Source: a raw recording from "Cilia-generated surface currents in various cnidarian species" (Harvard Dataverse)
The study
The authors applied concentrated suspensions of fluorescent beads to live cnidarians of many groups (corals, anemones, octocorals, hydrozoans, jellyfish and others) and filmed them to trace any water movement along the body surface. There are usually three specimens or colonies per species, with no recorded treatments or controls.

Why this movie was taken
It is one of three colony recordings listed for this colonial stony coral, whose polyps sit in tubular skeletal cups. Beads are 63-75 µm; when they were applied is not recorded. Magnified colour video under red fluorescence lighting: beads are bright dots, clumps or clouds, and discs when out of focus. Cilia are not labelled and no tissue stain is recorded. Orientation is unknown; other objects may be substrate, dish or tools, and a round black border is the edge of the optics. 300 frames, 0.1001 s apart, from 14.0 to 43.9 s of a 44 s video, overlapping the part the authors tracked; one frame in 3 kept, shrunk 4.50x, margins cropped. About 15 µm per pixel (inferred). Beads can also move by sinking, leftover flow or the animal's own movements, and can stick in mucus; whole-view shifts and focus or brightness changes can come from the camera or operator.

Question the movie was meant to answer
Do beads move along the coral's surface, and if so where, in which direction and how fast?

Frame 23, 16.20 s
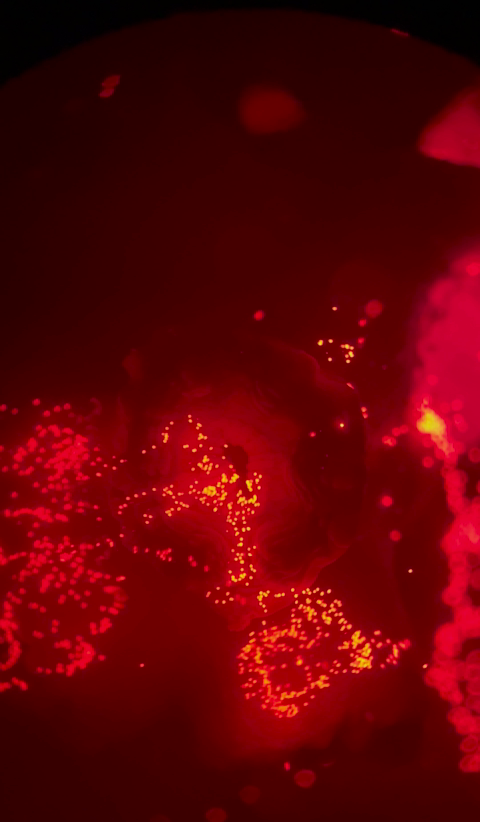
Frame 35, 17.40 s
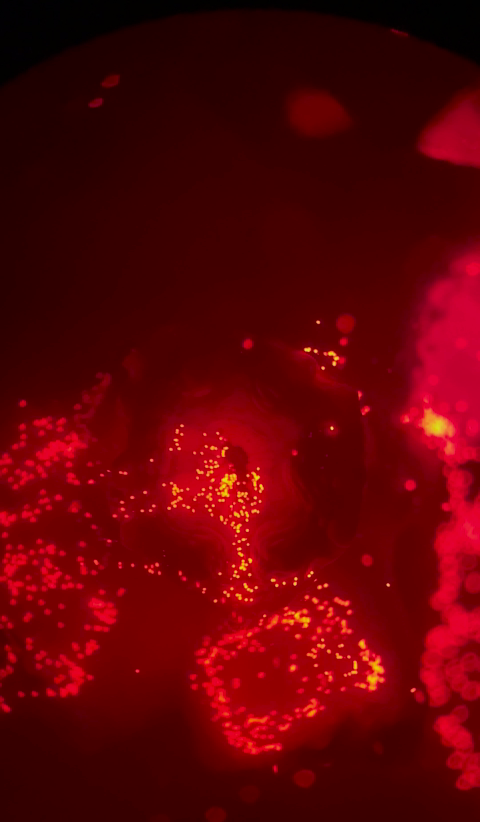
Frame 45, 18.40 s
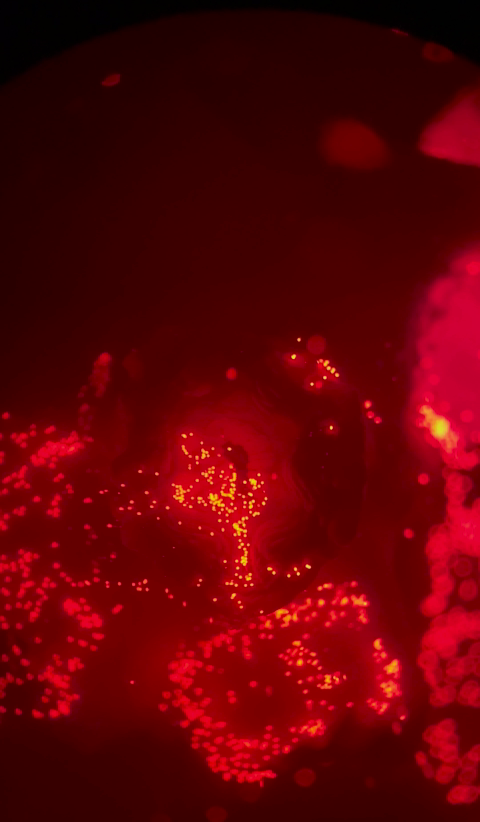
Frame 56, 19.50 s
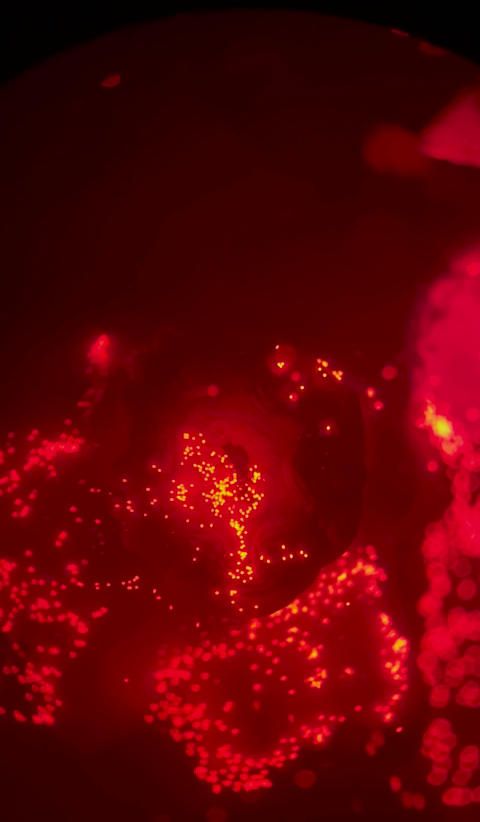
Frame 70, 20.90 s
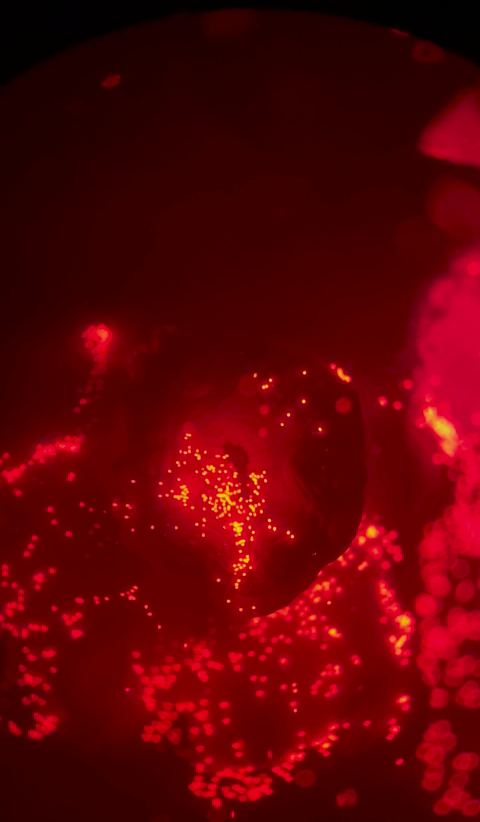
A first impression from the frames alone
Inward and outward bead movements meet in a stall zone short of the mouth. Beads close on the mouth from opposite sides of the disc until about 28 s, yet those beside the slit edge away at about 0.01-0.05 mm/s. The two movements meet about 0.5 mm from the opening, and no bead visibly enters. One uniform current cannot do this. Opposed ciliary tracts, slow outflow from the mouth with return flow, or a raised lip that beads slide off would each fit. In feeding transport I would expect inward movement to continue to the mouth. The inward part weakens as the jets decay, so leftover flow remains a serious rival.

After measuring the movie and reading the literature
Outward flow meets inward beads near coral mouth
On one sun-coral polyp, beads carried in across the disc met an outward flow from the mouth slit and many gathered about a third to half a millimetre short of it; a second recording, apparently of the same polyp, looks similar, but what drives the flow was not tested.

A cup-coral polyp might be expected to carry particles across its disc to the mouth. The first reader saw beads stop short while others edged away from the slit. Opposed movement is there, but its drive is untested: no arrested cilia, side view, full-rate frames or independent polyp were available.

Beads beside the slit move fast, losing most of their correlation within three frames early on. Still frames and loose tracking therefore mislead, and I used frame-to-frame ensemble correlation, with a two-frame lag and a shuffled control in two regions. Late in the movie beads leave the lower slit end at 150-190 um/s, faster than the 10-50 um/s first stated, and slow to zero about 28 px out, roughly 0.4 mm. Across nine time windows in two recordings, outward motion next to the slit appeared in eight on this axis, and outward followed by clearly inward motion in six. A second fan left of the upper slit was outward in nine of nine.

Three measurements limit the claim. The zero point was not fixed in the main movie, moving from about 0.2 to 0.4 mm as the inward part weakened, although a bead pile stayed in one place. In three axial windows the expected pattern was absent. And below the slit, frames 1-72 were dominated by inward motion, at weak correlation. Beads left of the slit move out and back, but closed loops were not shown. Keeping one frame in three can alias the early motion, a flat view can merge layers, and averaging near a static pile can pull velocities to zero.

The second recording is labelled colony 3, but framing and most landmarks match the main movie, so it is probably the same polyp. There is thus no independent repeat; colony 1's mouth was unresolved.

I favour an animal-driven outward stream opposing inward surface transport, at about 0.6. Leftover flow probably contributes to the inward side. Sinking off a raised lip, with beads caught in mucus, remains possible. No entry into the mouth was identified, but detected beads fell from about 160 to 92, so ingestion is not excluded.

The nearest paper opened, the source PMC13111671, already reports simultaneous toward- and away-from-mouth domains and names this species. Black corals have vortices at the open mouth, and Porites vortices vanish when cilia are arrested. What remains is a measured local detail in one polyp, possibly already in a supplementary figure I could not see.

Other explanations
1. Leftover flow from application: supported for part of the pattern, since inward motion dominates frames 1-72, the tract fades after about frame 150, and the zero point drifts outward as the inward part weakens. Poor for the outward fan, which persists and recurs. About 0.17 for the whole.
2. Raised lip and sinking or mucus-stuck beads: sedimentation was below 1 cm/min, i.e. up to about 167 um/s, close to the outward speed, so not excluded. Beads moving back toward the slit do not fit sinking alone. The static pile may be beads caught in mucus or relief. About 0.15 as main cause.
3. Slosh or vibration at 1.48 Hz: about 1 px rms per frame in the tract, about 0.09 px on stuck objects; a rough streaming estimate (inference, about 10 um/s) is too small. About 0.03.
4. Projection, aliasing or averaging: only one frame in three was kept, so early fast displacements can alias and their direction is unsafe; a 2D view can merge layers moving oppositely at different heights; window averages near a static pile are pulled toward zero and can help set the apparent zero line. Two-frame lags agree late below the slit. About 0.05 for the opposition itself, higher for the exact distance.

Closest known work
Nearest: PMC13111671 (opened in parts), same dataset: simultaneous toward/away transport on the oral disc, this species named, plus turning zones in Fungia. What is left as new is only the local detail: outward fans at both slit ends, a collecting edge about 0.3-0.5 mm out, and speeds, in one polyp; its supplementary figures may already show this.
PMC13319206 (opened at passages): Stichopathes vortices of 0.25 mm at the open mouth, likely driven by pharyngeal cilia, and 0.53 mm between mouth and neighbouring polyps; particles occasionally ejected. Similar kind and scale; different order, cilia imaged, uPIV.
PMC7200650 (opened at passages): Porites vortices of 200-500 um, absent when cilia are arrested; gives the causal test missing here, not mapped to a mouth.
Lewis and Price, cited in PMC13111671 (not opened): toward- and away-from-mouth flows in 35 coral species.
One Tubastraea search gave no paper on perioral flow.

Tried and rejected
Nearest-neighbour tracking at 3 px and 1.7 px gates: unreliable near the slit because beads move far per frame and are crowded. Integrated brightness as a test of bead loss: falls after an early rise, cannot separate ingestion from leaving or stacking. Contrast of outgoing and returning beads as a test for a vertical roll: no difference (82.9 vs 84.9). Net rotation as a test for closed loops: mixed signs (7 vs 8 of 15 turning tracks), so I withdraw 'recirculation' as shown. Inflow-to-outflow switch between about frames 73 and 133: suggestive only, low correlations and aliasing. Right-disc shift estimates in early frames failed (-80 px or more). My first draft called the zero line fixed; a check shows it moving in main, so that is withdrawn.

